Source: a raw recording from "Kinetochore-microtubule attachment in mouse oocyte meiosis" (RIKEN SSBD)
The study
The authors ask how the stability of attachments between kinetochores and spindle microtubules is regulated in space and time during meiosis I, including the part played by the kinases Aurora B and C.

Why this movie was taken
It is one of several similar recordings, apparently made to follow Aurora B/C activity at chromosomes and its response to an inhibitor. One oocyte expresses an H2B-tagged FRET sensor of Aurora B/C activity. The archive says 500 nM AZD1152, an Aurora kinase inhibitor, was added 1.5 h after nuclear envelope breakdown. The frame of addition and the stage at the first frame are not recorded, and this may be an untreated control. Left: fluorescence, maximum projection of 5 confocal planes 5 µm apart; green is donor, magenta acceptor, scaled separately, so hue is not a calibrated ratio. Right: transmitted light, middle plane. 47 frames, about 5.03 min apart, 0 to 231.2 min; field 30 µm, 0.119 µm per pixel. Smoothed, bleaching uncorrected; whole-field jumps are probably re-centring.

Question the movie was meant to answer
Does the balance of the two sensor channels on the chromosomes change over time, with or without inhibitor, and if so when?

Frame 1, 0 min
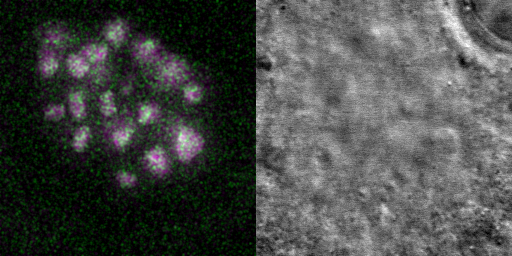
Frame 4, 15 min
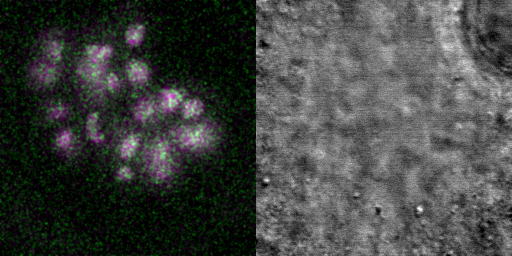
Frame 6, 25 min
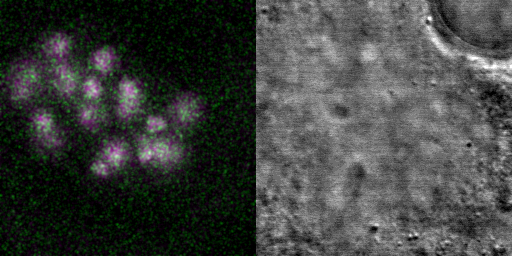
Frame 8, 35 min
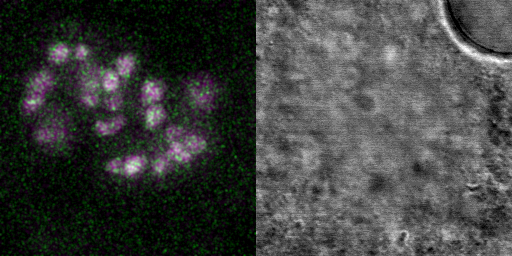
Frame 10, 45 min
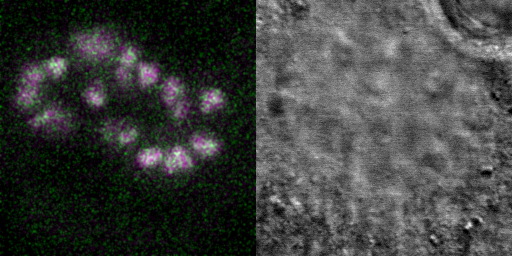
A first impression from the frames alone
Chromosomes appear to travel tens of micrometres past the round body toward the cortex. Seen: the field seems to be re-centred on the chromosomes, so the round body can serve as an internal landmark. At 0-60 min it lies beyond the upper right flank of the group. At 106-131 min it overlaps the group in projection. From 141 min it lies on the opposite side, and the cell margin enters view ahead of the chromosomes. By eye the group moves roughly 30 um relative to the body, mostly between about 90 and 146 min. Inference: the probable spindle is migrating to the cortex while its bivalents are still unaligned, so migration is uncoupled from congression. The notes dismiss most whole-field shifts as drift and never use this landmark. The round body could itself be moving, for example carried by cytoplasmic flow around an advancing spindle. The temporary losses of bivalents (116 and 126 min) and the wide spread near 136 min fall within this passage, so deflection around the body could explain them.

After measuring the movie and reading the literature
Chromosomes and a droplet-like body swap sides
In one mouse egg cell the chromosomes shift about 28 micrometres relative to a round, droplet-like body before dividing at the cell edge; the shift is real, but the flat recording cannot say how much is chromosome travel, how much is movement of the body and how much is turning of the cell.

The test needed to say which object moved, a stage, z or granule reference, cannot be run on this copy: cytoplasmic texture matches no better between neighbouring frames than between frames ten apart, although a known shift is recovered 16 of 16 times.

Oocytes in meiosis I carry their chromosomes from the cell centre to the cortex before casting off a polar body. The first reader noticed that a large round body changes sides in a field that follows the chromosomes. That is correct: the mean separation goes from (+14.8, -13.0) to (-11.5, -4.2) um, a relative shift of 27.7 um. Little happens in the first hour; 23.1 um accrues between 91 and 146 min.

The cell margin appears only at frame 29. At frames 31-39 chromatin stays 12.6-15.6 um from it without approaching, so steady travel toward the cortex is not seen there. Division at the margin comes at the end. Migration therefore happened by the end, but its share in the shift is unmeasured.

The shift is not unique. L25 gives 33.9 um and L2 18.6 um; L19 overlaps by eye only. L2 speaks against a pure migration account, since it has no anaphase. Matching the chromatin pattern under rotation, with all 20 synthetic controls recovered, shows turning in the same sense as the body in L25 (about 55 of 84 degrees, frames 25-31) and L2 (about 55 of 101 degrees, frames 1-16). In L25 before frame 25 it turns slightly the other way. In the main movie in-plane turning is too small. Rolling out of the plane remains possible, and a projection could then show a false passage.

Deflection around the body does not explain the missing bivalents at 116 and 126 min: in 2 of 2 frames the signal halves while the body sharpens, as in a focus jump. In L19 the body looks sharp in 5 of 5 similar frames, but a gradient measure rises in only 3.

The nearest published result is Colin and colleagues (PMC7054987): 11 of 12 injected droplets were centred in meiosis I while spindles moved outward. That fits the three usable late cell fits, but the main-movie speed of 0.42 um/min far exceeds their mean of 0.024 um/min.

What remains is one passage with scattered bivalents, cause unresolved. Uncoupling from congression and obstruction by the body are untested. The source abstract mentions neither; the paper could not be read.

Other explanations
1. Turning of the oocyte, about 0.35 as main cause. Tested in plane by rotational matching of chromatin patterns (all 20 synthetic controls recovered). L25 f25-31: about +55 degrees of chromatin turning against +84 degrees of body angle, same sense; but over f16-25 the chromatin turns about -15 degrees while the body still advances from -2 degrees at f19 to +52 at f25. L2 f1-16: about -55 against about -101 degrees, same sense. Main: up to 10 degrees per step, too little. Rolling out of the plane was not testable. For it in main: distance collapses and reopens with opposite sign, the body defocuses, and pattern match drops to 0.51-0.58 at f24-27; the focus jumps also lower that match.

2. Only the body moves. About 0.05 for the whole movie, because chromatin divides at the margin; not excluded for 90-146 min alone.

3. Two different bodies early and late: unlikely, one is followed in all of f1-41.

4. Deflection around the body causing the losses at 116 and 126 min: not supported. Focus jumps explain 2 of 2 in main. L19 has five near-empty frames at f19-34; the body edge looks sharp in 5 of 5, but a fine-gradient measure rises only in 3 of 5 (f25, 27, 31; f19 and f34 within baseline). A sixth, f46, has no signal at all and was not examined. The wide spread at f27-28 remains untested.

5. Migration uncoupled from congression: not shown. Cortical approach of unaligned bivalents was not measured and inhibitor status is unknown.

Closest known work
PMC7054987 (opened), Colin et al. 2020, is nearest. Same: large oil droplets in mouse oocytes in meiosis I coexist with outward spindle movement and polar body extrusion; 11 of 12 were centred before extrusion. Differs: droplets tracked against the cell centre, without possible AZD1152 or a FRET sensor; no droplet-chromatin passage in the passages read. Left as new: only the timing of one passage with scattered bivalents, cause unresolved.

PMC6959240 (opened for selected passages): FMN2- and organelle-driven spindle migration, with chromosome tracks.

PMC6168559 (opened for selected passages; abstract): pre-anaphase relocation and further migration after anaphase onset; relevant to f42-47.

PMC7363986 (opened): used only to identify the likely source.

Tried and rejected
- Granule registration: adjacent frames match no better (median 0.38) than frames 10 apart (0.37); a shifted, noised control was recovered 16 of 16 times. The null in a check printed empty and was recomputed.
- Unconstrained circle search failed in several frames; seeded fits replaced it. Seeds could bias blurred frames.
- Cell-circle fits unreliable in 10 of 13 frames.
- My earlier reading that L2 lacks the effect was wrong: tracking shows an 18.6 um shift.
- In-plane rotation tested; out-of-plane rotation not testable.
- Projection: fluorescence is a maximum projection of 5 planes 5 um apart and the body is seen in one middle plane. Rolling or a height change could therefore produce some of the apparent passage. Focus jumps change which bivalents enter the centroid, and some bivalents leave the field.

